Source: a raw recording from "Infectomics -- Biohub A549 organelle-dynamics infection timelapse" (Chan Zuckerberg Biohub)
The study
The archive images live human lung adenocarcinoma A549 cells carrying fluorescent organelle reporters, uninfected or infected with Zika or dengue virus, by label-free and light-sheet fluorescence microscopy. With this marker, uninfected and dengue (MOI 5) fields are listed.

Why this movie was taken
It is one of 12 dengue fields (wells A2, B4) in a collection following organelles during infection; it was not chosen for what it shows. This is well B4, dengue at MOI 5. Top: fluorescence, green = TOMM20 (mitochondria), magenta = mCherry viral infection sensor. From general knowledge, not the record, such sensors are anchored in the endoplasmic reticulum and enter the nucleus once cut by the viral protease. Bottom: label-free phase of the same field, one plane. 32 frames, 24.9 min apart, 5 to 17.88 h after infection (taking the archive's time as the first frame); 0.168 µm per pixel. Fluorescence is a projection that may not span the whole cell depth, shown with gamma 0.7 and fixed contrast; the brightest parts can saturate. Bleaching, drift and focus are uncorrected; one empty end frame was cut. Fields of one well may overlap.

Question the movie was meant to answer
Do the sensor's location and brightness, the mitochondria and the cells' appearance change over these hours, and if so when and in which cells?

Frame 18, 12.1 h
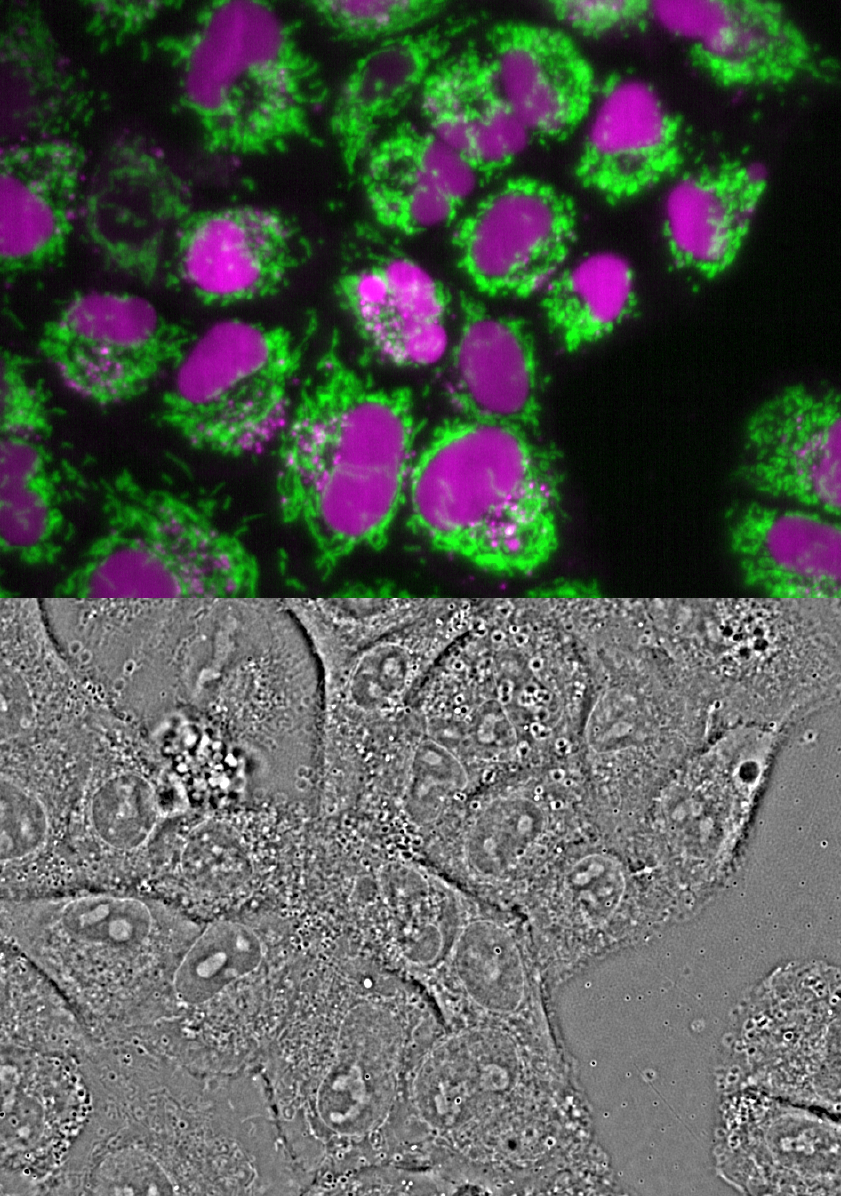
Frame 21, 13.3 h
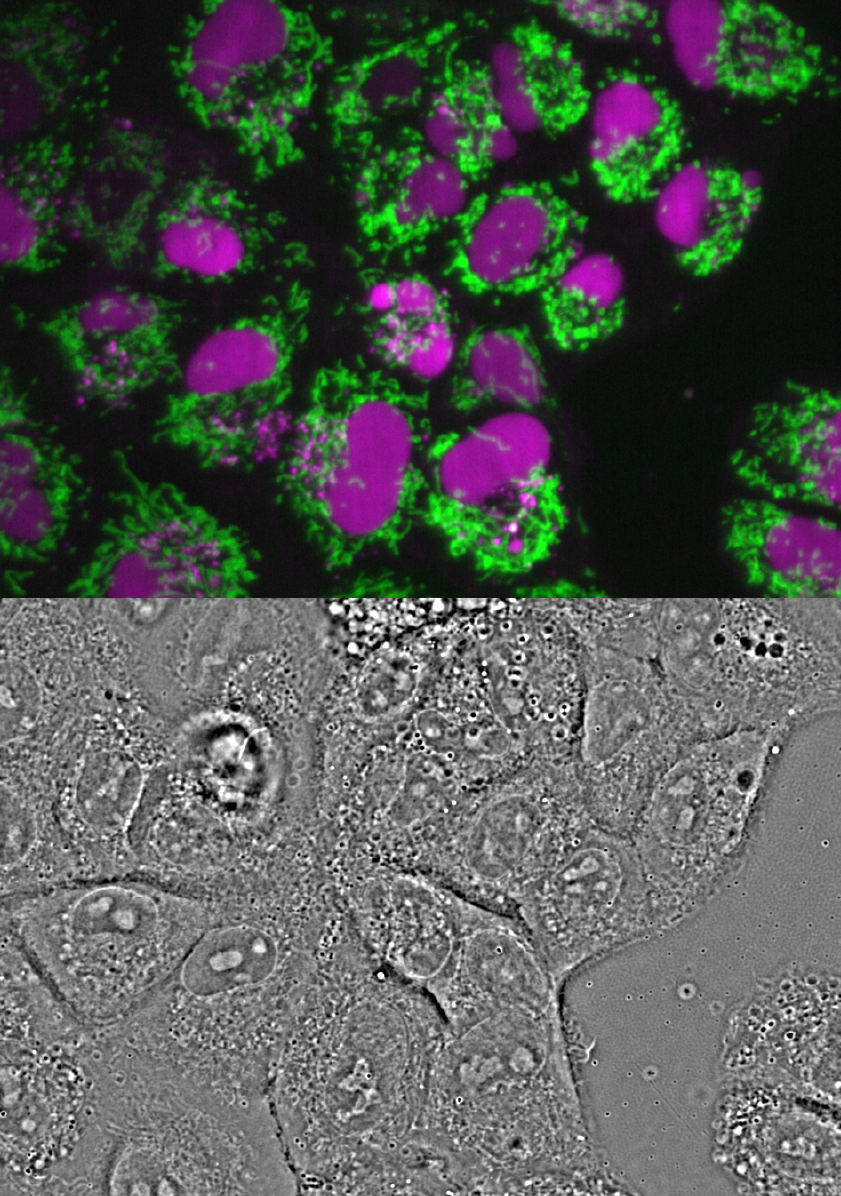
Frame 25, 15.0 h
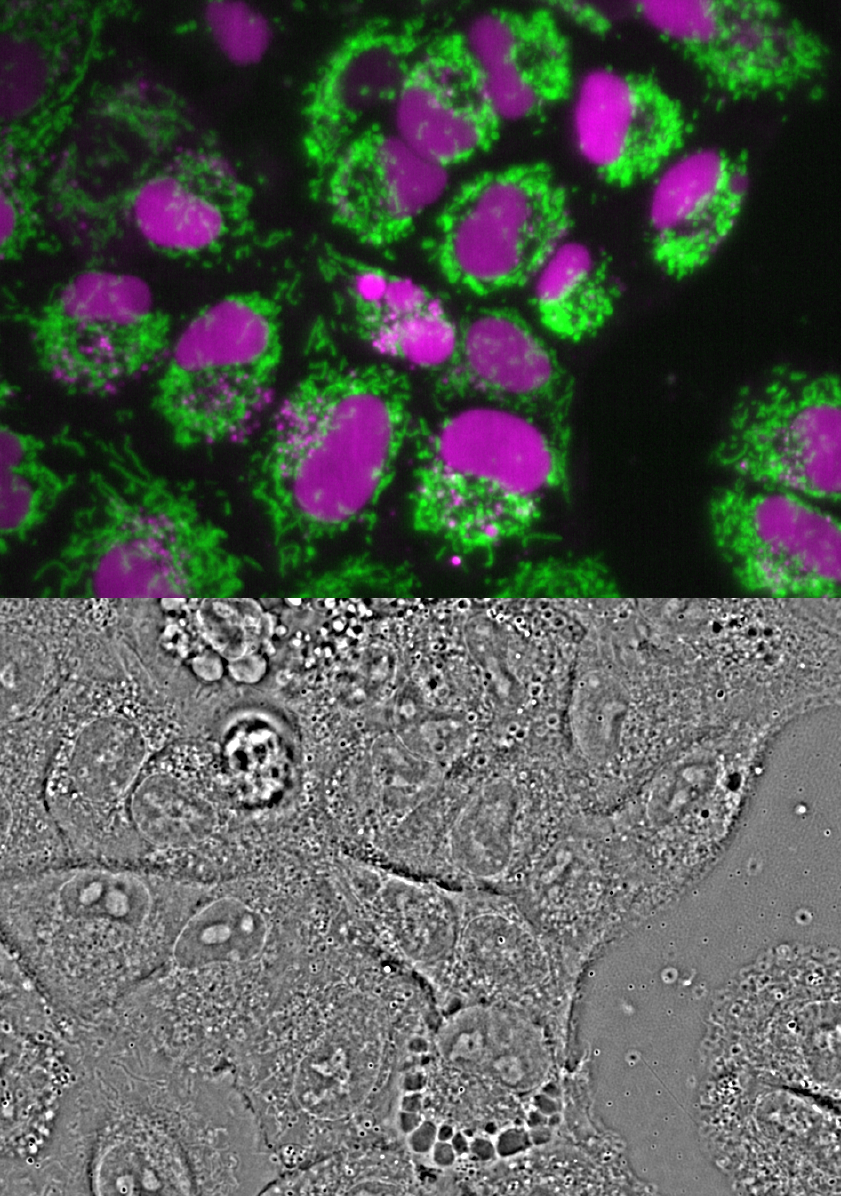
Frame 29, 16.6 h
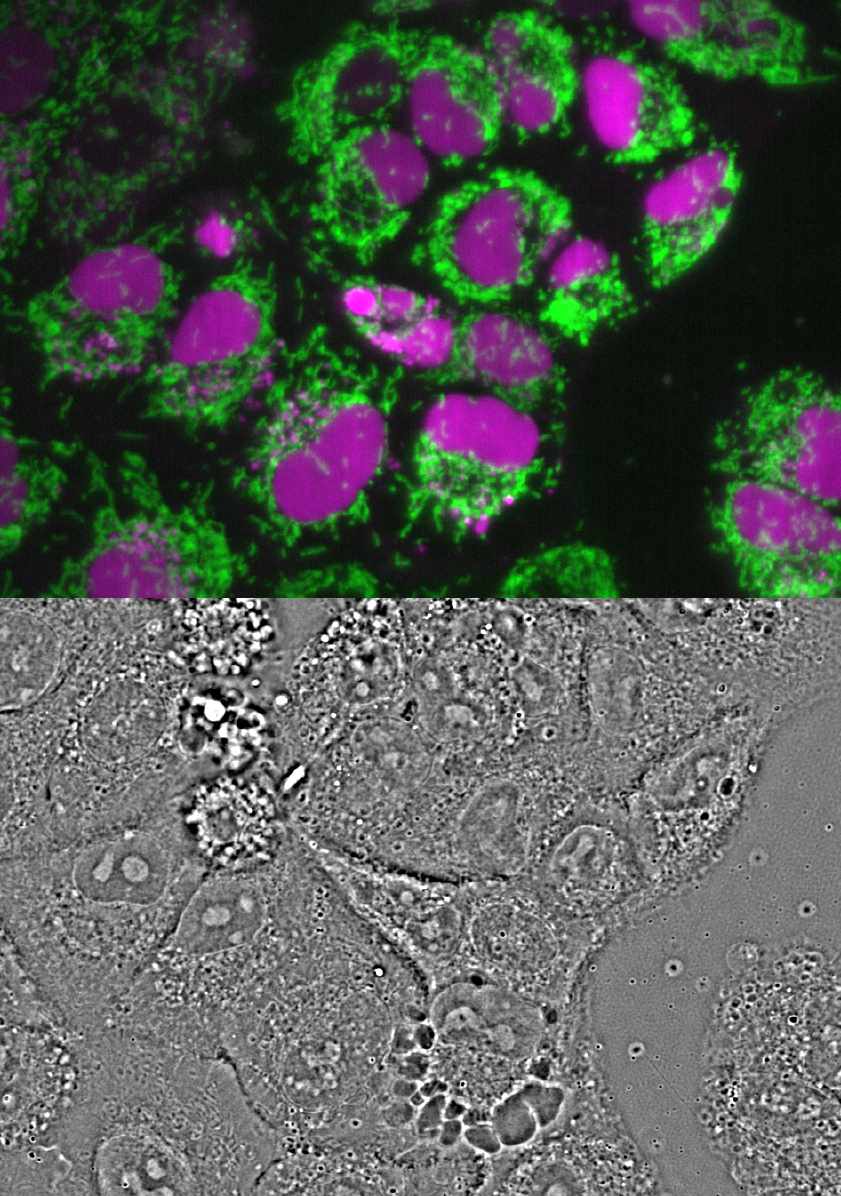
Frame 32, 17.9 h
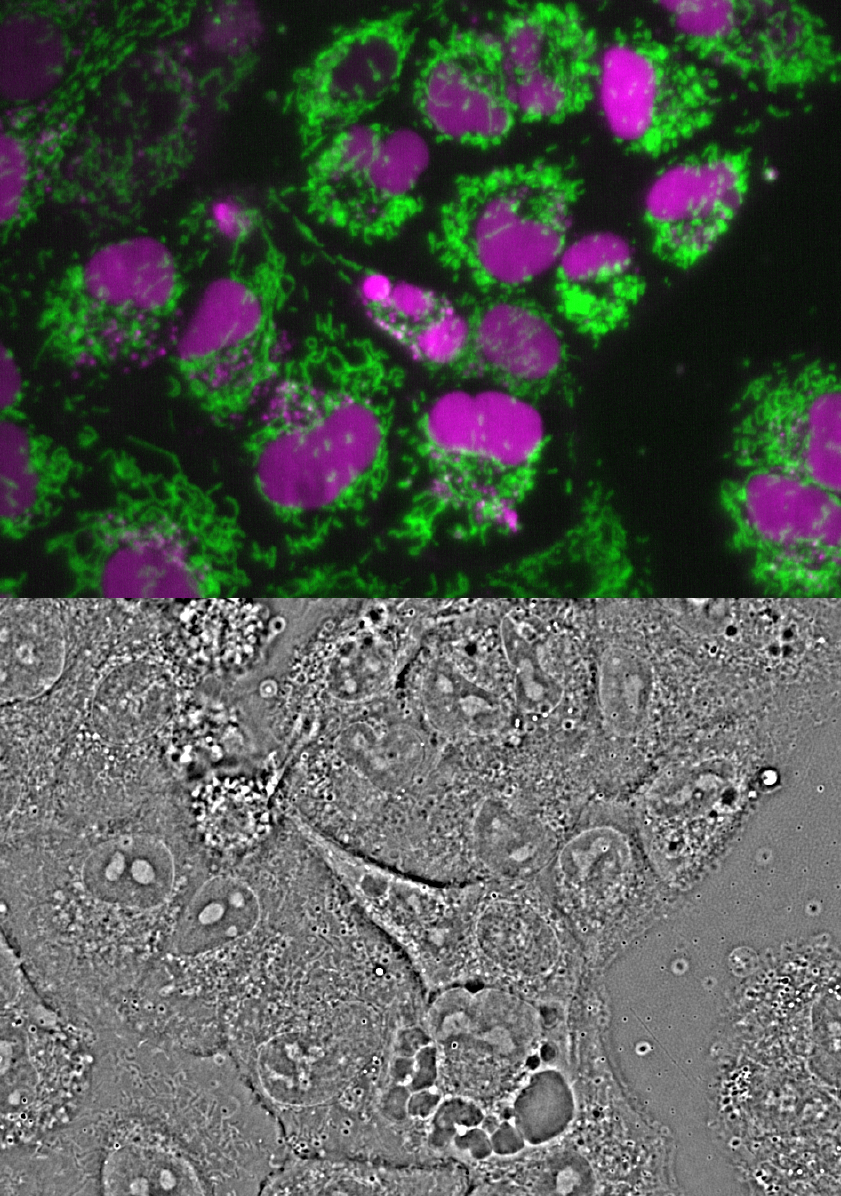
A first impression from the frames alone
One cell builds a peripheral belt of phase-dark vacuoles that coarsen for 4 h while it survives and its equally sensor-bright partner builds none. Frames: small vacuoles at 13.7 h become a chain by 14.1 h, then fewer and larger compartments, with an apparent late merger at 17.9 h. The cell keeps nuclear mCherry and thread-like mitochondria. Its partner has similar nuclear sensor and touches it, yet stays unvacuolated, so cleaved sensor alone does not predict the response. Known: low phase signal suits watery contents; macropinosomes, swollen endolysosomes (for example after loss of PIKfyve function) and dilated ER can look like this. Inference: a one-sided, synchronised onset favours a switch in membrane traffic, or an early stage of non-apoptotic vacuolating death (methuosis- or paraptosis-like).

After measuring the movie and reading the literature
One living cell suddenly fills with large vacuoles
In a dengue-exposed culture, one of two touching cells with similar infection signals grew a belt of fluid-like bubbles from about 13.7 hours and kept it, alive, to the end at 17.9 hours; this was seen once, and the cause is unknown.

What is missing comes first: there is no marker for the vacuoles, no viral stain, no z-stack and no film after 17.9 h. Cause, membrane origin and fate are therefore untested.

What is seen is one clear event. In well B4 the right-hand cell of a touching pair has ordinary granular cytoplasm until 13.3 h. At 13.7 h a row of small dark compartments appears near its border; by 14.1 h they form a chain, and they then enlarge, two apparently becoming one by 17.9 h. A detector applied to all frames found 0-4 dark objects before frame 23 and 12-20 afterwards. Its area readings peak at frame 29 and then fall because it loses parts of the largest compartments; a looser outline put the largest at 87.5 um2 in frame 32. The single-plane phase image rules out projection as the source, and the one large stage jump came after onset.

The belt appeared in 1 of the 2 cells of the pair, though their nuclear sensor was similar until frame 30. Thus, in this pair, the sensor did not predict the response. New belts were found in 0 of 5 other movies, each viewed at four time points. Nuclei are dark relative to perinuclear signal in the two uninfected movies and carry sensor in the B4 fields, but with a single event a link to dengue is no better than chance or local stress.

The vacuoles are not enriched in mCherry. A cell in another B4 field has vacuoles that do contain it, present at 5 h and kept by its daughters. This suggests different compartments, but weakly: some of that cell's vacuoles are dim, and dilution could darken lysosomes. A faint rim outside the belt and mitochondrial threads between vacuoles favour an intracellular position, though fluorescence is projected. Macropinosome-like vacuoles are slightly preferred to dilated ER, by inference.

Two possible accompaniments did not hold up. Mitochondria brightened relative to the partner before the belt, but their area did not shrink. The nucleus was smaller late, but the partner's was too.

The archive has no paper. The nearest known result opened is a review of Zika-induced ER vacuoles with paraptosis-like death; related vacuolation is known in Zika myoblasts, dengue-exposed blood phagocytes and drug-treated A549 cells. What remains new is a single filmed case in dengue-exposed A549 cells. Dextran, ER and lysosome markers and a census of all fields would settle it.

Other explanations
1. Vacuolation unrelated to infection (stress, light, an abnormal large cell), about 50%; the remaining 15% is left undecided. For: 1 event; partner spared; one B4 cell vacuolated already at 5 h; the target's nuclear sensor was high from 5 h without a large change at onset. Against: no belt in 2 uninfected movies, too few cells to decide.
2. Fluid pockets between or beneath cells, about 12%. For: the belt follows the cell border, single plane. Against: rim outside it, threads between vacuoles; both may be affected by projection.
3. Swollen mature endolysosomes, about 15% of the intracellular case. Against: vacuoles in the B4_001000 cell hold mCherry (74-89 inside vs 47-82 around in 4 frames), the belt's do not. Weak: one of those frames differs little (89 vs 82), some vacuoles of that cell are dim, and dilution could leave lysosomes dark.
4. Focus, drift or stage artefact, below 2%: the 15-pixel jump is at frame 25, after onset; neighbours do not change with it.
5. Committed methuosis or paraptosis: untested. No rounding or rupture by 17.9 h; thread-like mitochondria argue weakly against paraptosis.

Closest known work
Nearest opened: PMC6971992 (passages read), a review stating that Zika-infected cells, by time-lapse and electron microscopy, form extensive ER-derived vacuoles and die paraptosis-like (citing Monel 2017, EMBO J, searched for, not found, not opened). Same: flavivirus, filmed vacuolation. Differs: Zika, ER origin shown, death. Left as new: only a single filmed case in dengue-exposed A549 with a spared sensor-positive partner.
PMC7508361 (passages read): Zika myoblasts, vacuolation at 48 h, caspase-independent. Differs: virus, cell, time.
PMC8121593 (passages read): dengue added to blood raises vacuolated mononuclear cells, 82.5% vs 24.1% at 24 h, associated with TNF-alpha. Same: dengue. Differs: phagocytes, stained samples.
PMC9267113 (passages read): jaspine B gives A549 macropinocytic, lysotracker-negative vacuoles. Same: cell line. Differs: drug, no virus.
PMC9640912 (passages read): ER-anchored dengue sensor, nuclear from about 8 h; no vacuole passage returned.
PMC11581322 (abstract only): BK polyomavirus entry vacuolates a fraction of kidney cells.

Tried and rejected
Tests the claim needs that could not be run: fluid-phase dextran, LAMP1/Rab and ER-lumen markers; viral stain; z-stacks; imaging after 18 h; a per-cell census of all 24 fields (5 of 8 listed movies allowed). Whole-field dark-object counts mix texture, granules and edges: objects of at least 4 um2 reached 37 in the main movie (frame 25), 24 in B4_002000, 21 in B4_001000, 15 in A2_001000, 9 and 15 in the A4 movies; since they are not vacuole-specific they are not used as a rate. Counts from the first segmentation include nuclear texture and are not used. Mitochondrial compaction and nuclear shrinkage, claimed in my first draft, are withdrawn as measured results: TOMM20 area did not fall, and the partner's nuclear area also fell late. Separation from lysosomes is reduced to 'no mCherry enrichment'.
Display and projection: vacuoles are seen in a single phase plane, without projection; contrast filtering can exaggerate dark interiors but not create a lasting belt in one cell. Fluorescence is a projection, so light above or below can mask exclusion and place threads falsely between vacuoles.

